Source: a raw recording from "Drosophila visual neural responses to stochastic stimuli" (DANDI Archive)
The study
The authors altered ion channel expression in single cell types of the fly motion-detection circuit to ask how the timing of excitatory and inhibitory inputs sets the speed tuning of the direction-selective T4 (light edge) and T5 (dark edge) neurons.

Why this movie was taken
It is one of many recordings, here from a female that is, by its label, a genetic control: cac (calcium channel cacophony) RNAi transgene with no target cell type. T4 and T5 carry GCaMP6f (brighter when calcium rises), imaged by two-photon (930 nm) in the optic lobe of a living fly. Left: fluorescence. Right: change from each pixel's 25th percentile in this clip (dF/F, -100% black to +752.7% white), dim pixels damped. The clip covers 0 to 59.69 s, the first 780 of 12762 raw frames, 4 averaged per frame (about 0.31 s), using the stated 13 Hz (the series header says 3 Hz, taken to be an error). Visual stimuli were used in the session, but what was shown and when is not stored. Frames appear already motion-corrected; 130 raw frames were shifted back, leaving black margins and possible jumps. Horizontal stripes or uniform flicker are probably stray stimulus light. Bleaching is uncorrected; scale and orientation are unknown. The clip was not chosen for its content.

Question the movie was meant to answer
Does calcium in T4 and T5 neurons of this control fly change during the session, and if so, where and when?

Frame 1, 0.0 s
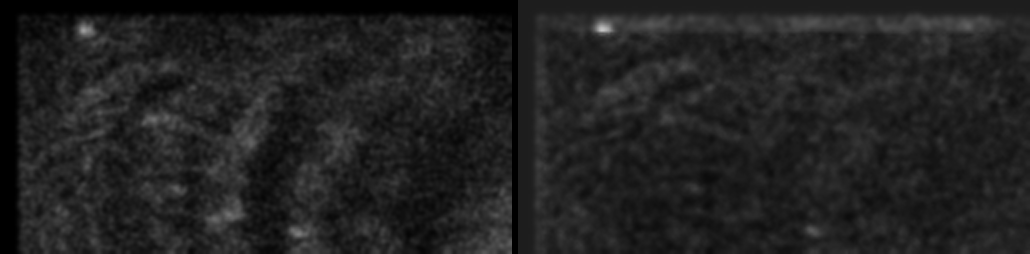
T4 and T5 are the first strongly direction-selective neurons in the fly's motion pathway. From other work, T4 dendrites in the innermost medulla layer compare excitatory and inhibitory inputs from neighbouring points in space for moving light edges, and T5 dendrites in the outer lobula do the same for dark edges. Their axons enter the lobula plate, where four layers each receive one preferred direction. A preferred edge makes the inputs depolarise the cell, calcium enters, and GCaMP6f brightens. The study shifts input timing by changing ion channels. Here the cacophony RNAi has no target cell type, so calcium channels should be intact and responses near normal.

At the start, most of the labelled neuropil sits near its resting calcium level: GCaMP6f outlines dim, curved bands separated by darker gaps, probably layered T4/T5 arbors, though I cannot assign the neuropils without orientation. Two compact sites stand out, one in a corner and a weaker one at the opposite edge. Both exceed their own baseline, so they may be locally active terminals or dendrites, but one averaged frame cannot exclude tissue displacement. Faint, elevated curved lines could likewise be weak activity or misalignment; the bright strip along the border is probably a shift artefact.

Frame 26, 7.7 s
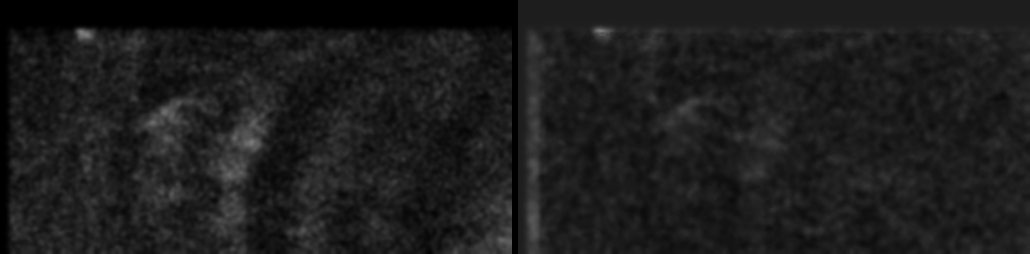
Small groups of T4/T5 processes may show brief, weak calcium rises, while most of the labelled neuropil stays near baseline. At about 1.2 s, patches in and beside the arched arbor brighten, then fade by 2.5 s. Weak patches appear in distant parts of the field at 3.7 s, and by 6.5 to 7.7 s the arched arbor's edge and the neighbouring band are modestly elevated. The band and dark gap keep their place, so sideways motion does not explain these changes, though a small change of depth could.

The diffuse background, probably stray stimulus light, stays flat throughout. No large light or dark edge therefore seems to be crossing the screen, and in four other control flies of this dataset the same seconds are mostly quiet too. These flickers are more likely spontaneous activity or slight shifts than edge responses.

The corner site is a lasting bright structure that drifts partly with the image border rather than with the band, so I would not read it as active neuropil. The opposite-edge site dimmed gradually after 1.2 s, consistent with falling calcium or loss of focus.

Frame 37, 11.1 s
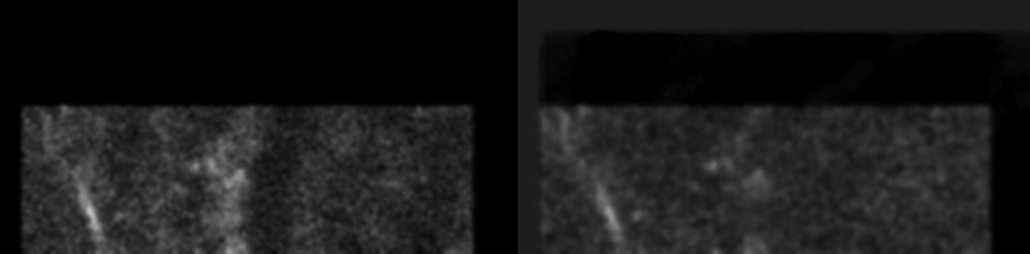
A small group of T4/T5 processes produces the clearest calcium transient so far, probably a response to a visual stimulus. A compact stretch of the band bordering the dark gap is already bright at 8.6 s, peaks at 8.9 s and loses more than half its signal between 9.2 and 9.5 s, while the gap stays in place. Neuropil across the gap brightens more diffusely at 8.9 to 9.8 s, and weaker elevation moves lower in the band by 9.8 to 10.5 s.

The diffuse background begins to climb from 8.3 to 9.2 s, as if the screen is growing lighter. In two of four other control flies, neuropil starts brightening in the same seconds. That timing favours activity driven by a light edge, hence probably T4, over chance motion.

Thin, straight processes brighten gradually from 8.9 s into a branching pattern. They could be axons or cell-body fibres loading with calcium, or structures entering focus. At 10.2 s a strip of the image is lost, but the tissue still in view stays aligned, so this looks more like a registration step than a large movement of the brain.

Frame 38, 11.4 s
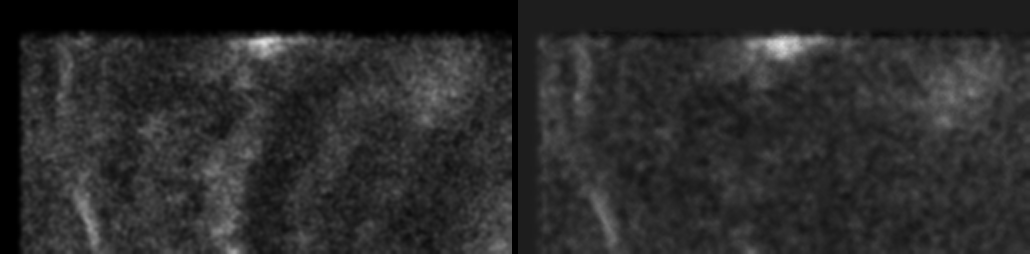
The imaged strip that had been lost returns, so most of this change is tissue re-entering view rather than neurons switching on. The band and gap that stayed visible have barely moved. The brightest site, a compact patch of T4/T5 neuropil at the upper end of the band beside the dark gap, lies in the recovered tissue. Its GCaMP6f signal is well above its own baseline, so these processes probably hold high calcium, but I cannot see when the rise began. The diffuse elevation across the gap is also mostly in recovered tissue, although its lower fringe, visible before, brightens slightly.

The background light is still climbing, as it has since about 8.3 s, so a light edge may be crossing the screen. An edge now reaching the part of the visual field mapped at the band's upper end would light that patch.

Small spots along the band fade within 0.3 s. In other control flies whose tissue holds still, some active spots also lose most of their signal in one or two of these time steps, so this speed alone does not require a change of focus. The slanting process dims but persists.

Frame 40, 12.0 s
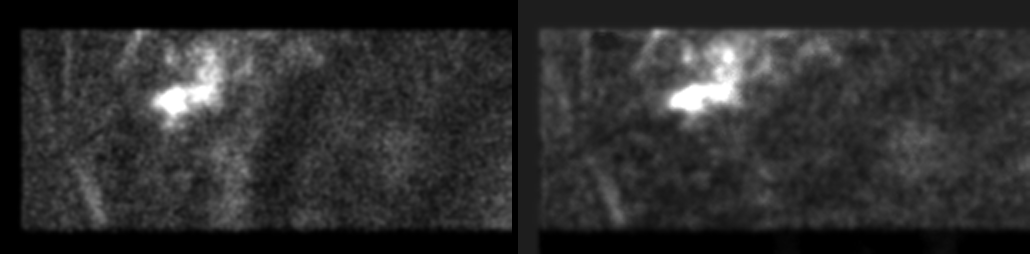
A group of T4/T5 processes undergoes a very strong calcium rise, and a visual stimulus is its likeliest cause. At 11.7 s a cluster of spots and a short oblique process brighten beside the band's upper end, on the side away from the dark gap. By 12.0 s the process and the cluster's lower part have become one sharply bounded patch, the brightest signal so far. That tissue was in view and dim at 11.4 s, so re-entry at the border cannot explain it.

A rise within 0.3 s suits GCaMP6f. The background light is climbing, and four other control flies of this dataset show strong local activity in the same second, which independent movements of separate brains would not produce. The rising light points to T4 cells and a light edge, although the stimulus itself is not recorded.

The tissue is also displaced at 12.0 s and new thin processes appear, so some of the change in shape may be motion. The rest of the band stays near baseline, as expected if only the cells viewing the edge respond.

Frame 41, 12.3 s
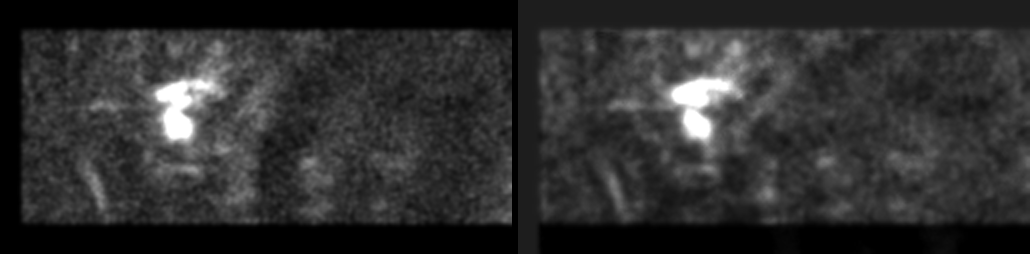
The calcium rise is moving on to neighbouring T4/T5 processes. The patch from 12.0 s stays bright but becomes narrower, and a second compact body lights directly below it, farther from the band's upper end, in tissue that was near baseline 0.3 s ago. Most of the upper cluster fades over the same interval. A light edge crossing the visual field should do this in a retinotopic neuropil: each group of cells responds as the edge reaches its part of the map, and calcium falls behind it.

The loss of the cluster is quick, but not unusually so: in other control flies with steadier tissue, active spots also commonly lose half their signal or more within two such steps. The tissue remains somewhat displaced and short, thin processes appear on either side of the patch, so a change of depth may add to the redrawn outline. It is a poor explanation for the ordered advance by itself.

Across the gap, small spots appear at a similar level of the tissue. They are weak, but they could be a second branch or layer responding to the same edge.

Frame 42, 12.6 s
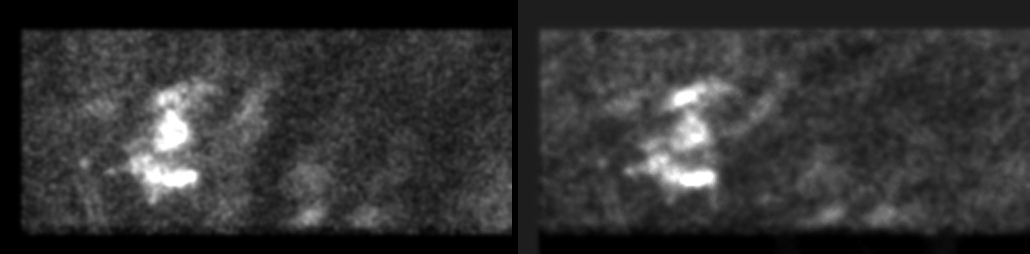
Activity advances to a third group of T4/T5 processes. An elongated body flares beyond the second, where only a faint short process was visible at 12.3 s, and patchy signal joins it on the side away from the dark gap. Meanwhile the first patch shrinks and the second dims and turns mottled, but both stay above baseline.

From 11.4 s the brightest point has therefore stepped steadily from the band's upper end toward its lower end, leaving a fading trail. A moving edge does this in a retinotopic map as successive cells take up calcium and GCaMP6f decays behind them. Spots across the gap brighten too and lie farther down than those at 12.3 s, so a second set of T4/T5 arbors probably follows the same edge, although it lies close to the image border.

The tissue is still displaced and the slanting process weakens, so motion may shape the outlines. The background light nears its highest level, consistent with a light edge that has covered most of the screen.

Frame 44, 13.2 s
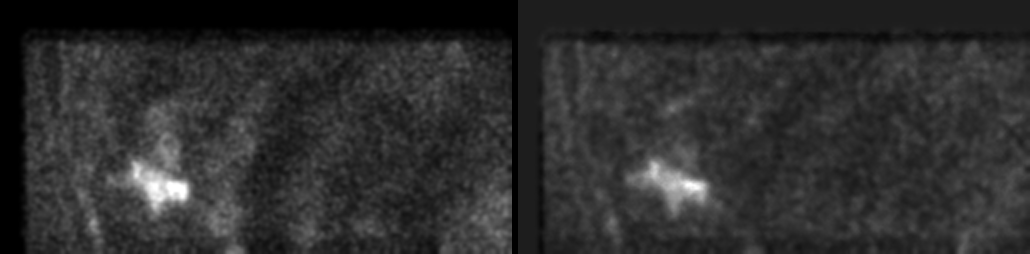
The calcium sequence along these T4/T5 processes is ending. The third body peaks at 12.6 to 12.9 s, when it fills out into a branched shape with short arms and a side process, like an arbor loaded with calcium. By 13.2 s it has dimmed but kept much of that outline, as GCaMP6f decay would look. The first patch and second body fade through 12.9 s and are almost at baseline by 13.2 s, so the sites have dimmed in the order they lit. No comparable fourth body appears farther along, even though more tissue there is now in view.

The displaced tissue is almost back in register by 13.2 s with the third body still in place, which argues that this body is active neuropil and not a structure carried through the focal plane. The background light stops rising at about the same time, as it would once a light edge has finished crossing the screen.

The spots across the gap fade together with the sequence, which fits a shared stimulus, though the moving image border leaves them less certain.

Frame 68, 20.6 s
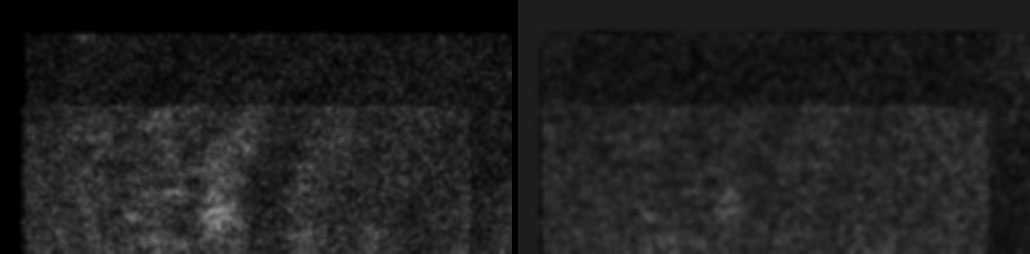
The T4/T5 processes return to rest and stay there: the third body fades in place, is almost gone by 14.5 s, and no comparable rise appears through 19.4 s. Loss within 1.3 s is compatible with calcium being cleared and GCaMP6f releasing it. The tissue holds steady throughout and the straight process nearby is still visible at 14.5 s, so focus does not explain the loss. A short, faint process remains near the third body's position, perhaps part of the same arbor at resting calcium.

The background light holds near its raised level through this period. Direction-selective cells should be quiet when the screen is bright but nothing crosses their receptive fields, so this pause is what a constant light level predicts.

The band beside the dark gap stays brighter than its surroundings but near its own baseline, so this contrast mainly reflects labelled anatomy. Low in the band the signal begins to creep up from about 20.0 s. At 20.6 s part of that average has lost a strip of image, but the band itself has not moved, so this small rise could be the start of a response.

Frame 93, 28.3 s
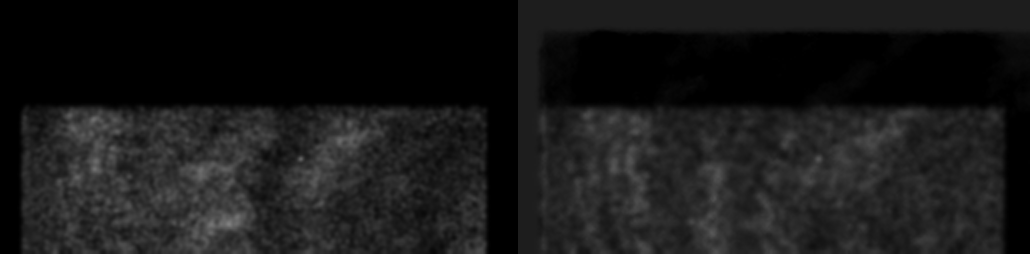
T4/T5 neurons respond in two steps as the background light falls. First, a stretch low in the band beside the dark gap gains calcium from 20.6 s, peaks at 22.2 s and is back at rest by 23.4 s, while band and gap keep their outline.

Then activity sweeps through the tissue. At 24.0 s a bright cluster appears at the band's upper end; by 24.6 s spots in the arched arbor and the adjoining band light; by 25.2 to 26.2 s the brightest sites are low in both, and the upper end has dimmed. The same tissue stays in register, so the calcium is moving from cell to cell and the brain is not. A dark edge crossing the retinotopic map would do this, and the falling light makes T5 the likelier cells. Four other control flies are also active between 20 and 26 s. Thin straight processes brighten alongside the arbors and are probably neurites that also carry calcium.

From 27.1 s fine detail is lost across the labelled tissue, so a real change of depth begins here. The diffuse stripes beside the gap at 28.3 s are not clear responses.

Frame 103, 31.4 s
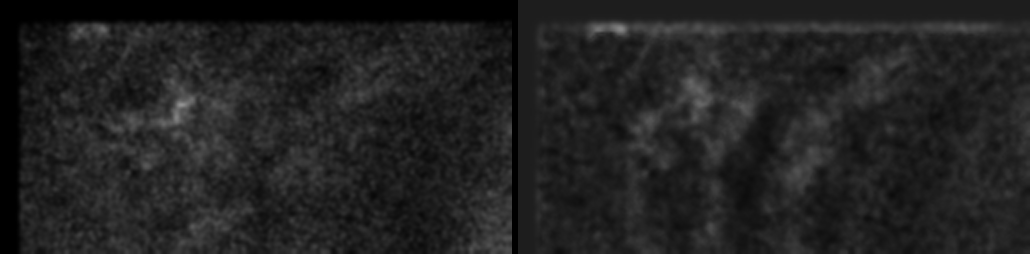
The brain is probably moving through depth, carrying different T4/T5 processes in and out of the focal plane, so no clear calcium response can be isolated here. As tissue returns at 28.9 s, a thin, wavy process stands out well beyond the arched arbor, on its side away from the band. By 29.2 s it is sharp, with a compact bright site low in the band, and by 29.8 s it has lost its outline as the tissue shifts again. The patch across the gap at 29.5 to 29.8 s accompanies that shift.

At 30.5 to 30.8 s the processes are dim and lack fine detail, and the tissue no longer resembles its resting appearance. By 31.4 s a short, branched process stands out beside the arched arbor, in tissue that was visible but dim at 30.8 s. A local calcium rise could act this fast, but the band and gap have lost contrast in the fluorescence, so a new plane is at least as likely. The dF/F stripes beside the gap may similarly reflect mismatch with the baseline tissue.

The background light is low, and other control flies of this dataset are quiet in these seconds, which also weighs against a stimulus response.

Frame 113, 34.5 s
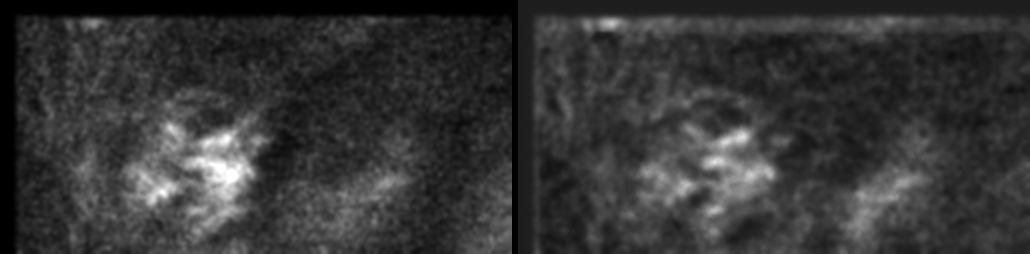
T4/T5 processes beside the band's upper end carry a real calcium rise, although it builds while the brain is moving through depth. From 31.7 s an oblique process brightens and stays bright, in roughly the same place, through 33.8 s. A rounded patch joins it on its lower side by 32.9 s and widens, and an elongated site farther down the band strengthens by 33.8 s. By 34.5 s the brightest cluster lies well below the oblique process, which has faded.

Such sustained, growing signal that works its way down the tissue fits neighbouring arbors taking up calcium in turn. The background light starts to rise at about 32 to 33 s, and four other control flies become active within about a second of this, so a light edge is the likely trigger and T4 the likely cells.

Across the gap, signal appears as a diffuse patch at 33.5 s and has moved lower by 34.5 s. This follows the main sequence and makes a second responding set of arbors plausible. Tissue matches its resting appearance poorly until 34.2 s, so individual outlines, including the thin straight processes, should not be taken at face value.

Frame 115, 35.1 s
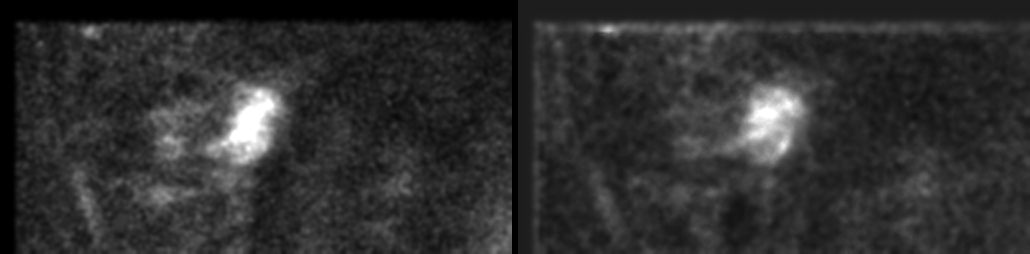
Calcium becomes concentrated in T4/T5 arbors of the band, and the activity turns toward the band's upper end. By 34.8 s a sharply bounded oblique body flares where only a weaker streak lay at 34.5 s. By 35.1 s it has become a broader, mottled patch lying slightly higher and closer to the dark gap, while the lower sites fade. GCaMP6f can rise and fall this fast.

The tissue is again close to its usual register in these two frames, so the activity itself seems to have moved. Background light is still raised above its level at 32 s, and other control flies are strongly active in the same seconds. An edge crossing the retinotopic map can explain both the concentration of the signal and its shift.

A slanting straight process emerges on the far side and persists. It may be a neurite taking up calcium with the arbors, or a structure from a slightly different depth, so some of the redrawn outline could still be focus.

Across the gap, the oblique band of 34.5 s breaks up and fades.

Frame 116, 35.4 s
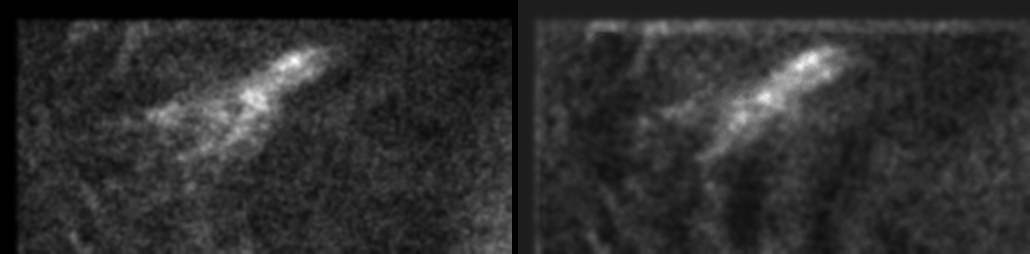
The activity continues toward the band's upper end, but the view of it also changes. Within 0.3 s the mottled patch gives way to a long oblique strip that reaches past the patch's upper edge and forks at its lower end, with its brightest part now higher than any point of the patch. The former centre of the patch still holds about half its signal, which is ordinary GCaMP6f decay for this dataset, so calcium moving on to the next arbors explains the fading there.

The new outline is harder to explain by calcium alone. The slanting process fades as another short process appears near the border, and dark dF/F stripes below show that the labelled band no longer matches its baseline. A change of depth therefore probably accompanies this step.

The strip is beaded, with several bright spots along a fainter length, which suits a bundle of neurites with swellings or terminals better than a smooth autofluorescent object. Across the gap, nothing distinct responds.

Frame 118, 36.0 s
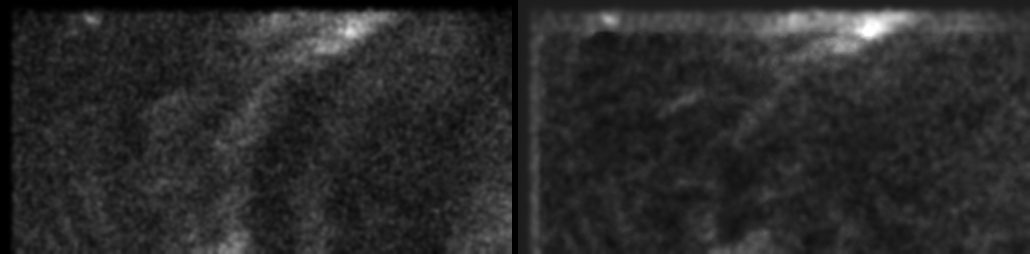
The sweep of activity reaches the upper edge of the imaged T4/T5 band and leaves it, while the lower band returns toward resting calcium. By 35.7 s the strip has lost its fork and beads and become a softer, curved band. By 36.0 s its lower stretch is only a dim outline beside the dark gap, which is visible again, and the dark dF/F stripes have faded, as expected when the tissue matches its baseline better.

Since 34.5 s the brightest site has moved steadily toward the band's upper end, as it would with an edge crossing retinotopic neighbours. Each site it leaves has kept roughly half its signal after 0.3 s and little after 0.6 s, within the range seen in other control flies with steadier tissue. The brain is still somewhat displaced, so shape changes remain partly motion.

The peak dF/F at 36.0 s lies in tissue at the image border, where baseline is unreliable; fluorescence there is high but no brighter than the strip was, so I would not call it a stronger response. Low in the band, another patch brightens at the opposite border, which is ambiguous.

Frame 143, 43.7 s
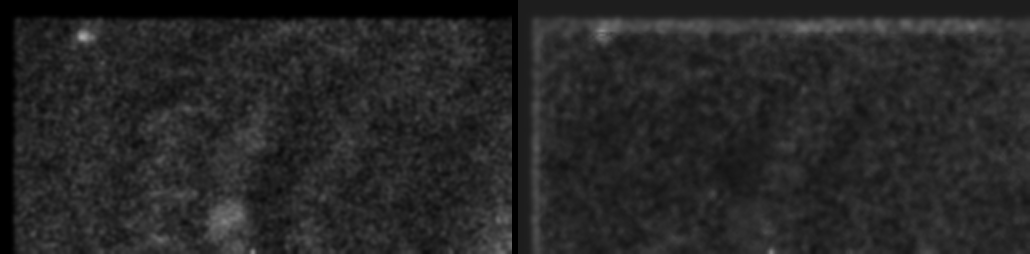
The T4/T5 neuropil settles near resting calcium after one more local rise. The bright arbor at the band's upper end is gone by 37.2 s and does not return. The patch low in the band peaks at 36.6 to 37.2 s and then returns close to baseline by 38.5 s. It touches the image border and the tissue is poorly matched until about 38 s, so displacement could contribute; but other control flies of this dataset also have local rises at 37 to 38 s, which makes a visual response plausible.

From 40.0 s the brain is steadier. The band is visible in fluorescence but almost absent in dF/F, so its contrast reflects labelled anatomy. The background light stays at its raised level, and three of four other flies are mostly quiet too. T4 and T5 should rest like this while a bright screen is unchanging, so the quiet is not a failure to respond.

A rounded body low in the band becomes conspicuous from 42.8 s with only a weak rise above baseline, probably a dense group of dendrites or terminals with slight activity.

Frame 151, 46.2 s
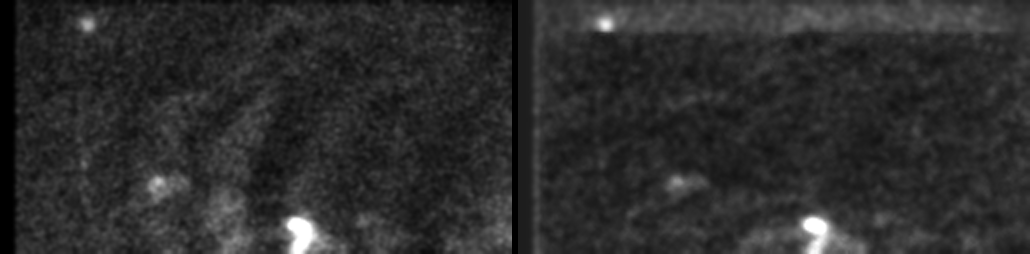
T4/T5 neuropil becomes active again, first weakly in the band and then intensely beside the dark gap. The rounded body low in the band brightens to about twice its earlier signal at 44.3 s and is back near rest by 45.2 s, while the tissue holds still: a small, local calcium rise.

Through 45.5 s the tissue at the lower end of the gap is dim. A small patch appears there by 45.8 s and grows into a sharply bounded, hooked body by 46.2 s. A smaller site beside the band, away from the gap, brightens at the same time.

GCaMP6f could rise this quickly. The gap and band keep their pattern with only a small vertical offset, so the anatomy is not being replaced by a new plane, and two separate sites lighting together fit a stimulus reaching one level of the retinotopic map on both sides. Neuropil in two other control flies is also brightening within these same fractions of a second. Calcium driven by a visual stimulus is therefore the better explanation, although the image border moves as the flare begins and some shift in focus cannot be excluded.

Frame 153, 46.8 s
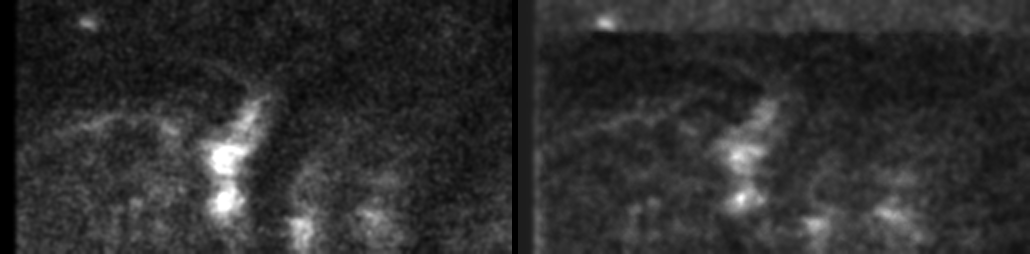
The T4/T5 band beside the dark gap undergoes a real calcium rise that builds upward from its lower end. At 46.5 s a compact patch low in the band brightens, with a weaker one above it. By 46.8 s the lower patch holds its place, the upper one has grown into an irregular body, and moderate signal extends up the band. That stretch was in view and dim at 46.5 s, so re-entry does not explain it. Part of the 46.5 s average has lost a strip of image, but band and gap still match their resting pattern well, so the tissue being compared is the same.

A rise that builds in place and follows the band's edge suits GCaMP6f loading in neighbouring arbors, and its upward order fits a moving edge. Across the gap the hooked body shrinks and dims while a diffuse patch farther out strengthens, so a second set of arbors seems to respond together with the band. Strong activity occurs in other control flies in the same second.

A thin process arches toward the band and sharpens at 46.8 s. It could be a neurite filling with calcium or one coming into focus.

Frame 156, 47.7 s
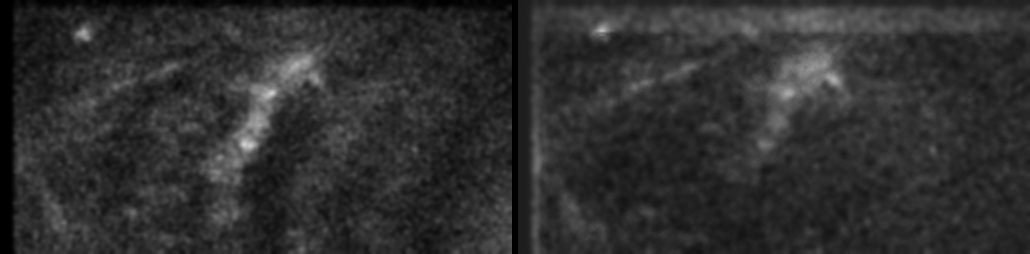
The calcium rise travels up the T4/T5 band and decays behind. The lower patch drops sharply by 47.1 s as the irregular body above it widens upward. By 47.4 s that body is mottled and dimmer, with one compact spot persisting beside the dark gap, and a curved arm appears at the band's upper end. By 47.7 s the arm is the most elevated region.

The older sites leave dim, recognisable remnants in place, as GCaMP6f decay would, and the order suits an edge crossing retinotopic neighbours. The band and gap keep their resting pattern throughout, so an oblique structure sliding through focus is now the weaker alternative. This travel is upward, like that at 34.8 to 36.0 s and opposite to the downward order at 11.4 to 13.2 s and 24.0 to 26.2 s, as if the edge had changed direction.

A straight slanting process replaces the arch within 0.6 s, so thin processes still come and go. Across the gap, the hooked body and diffuse patch fade by 47.4 s while weaker, more diffuse signal appears higher up, consistent with the same upward sweep.

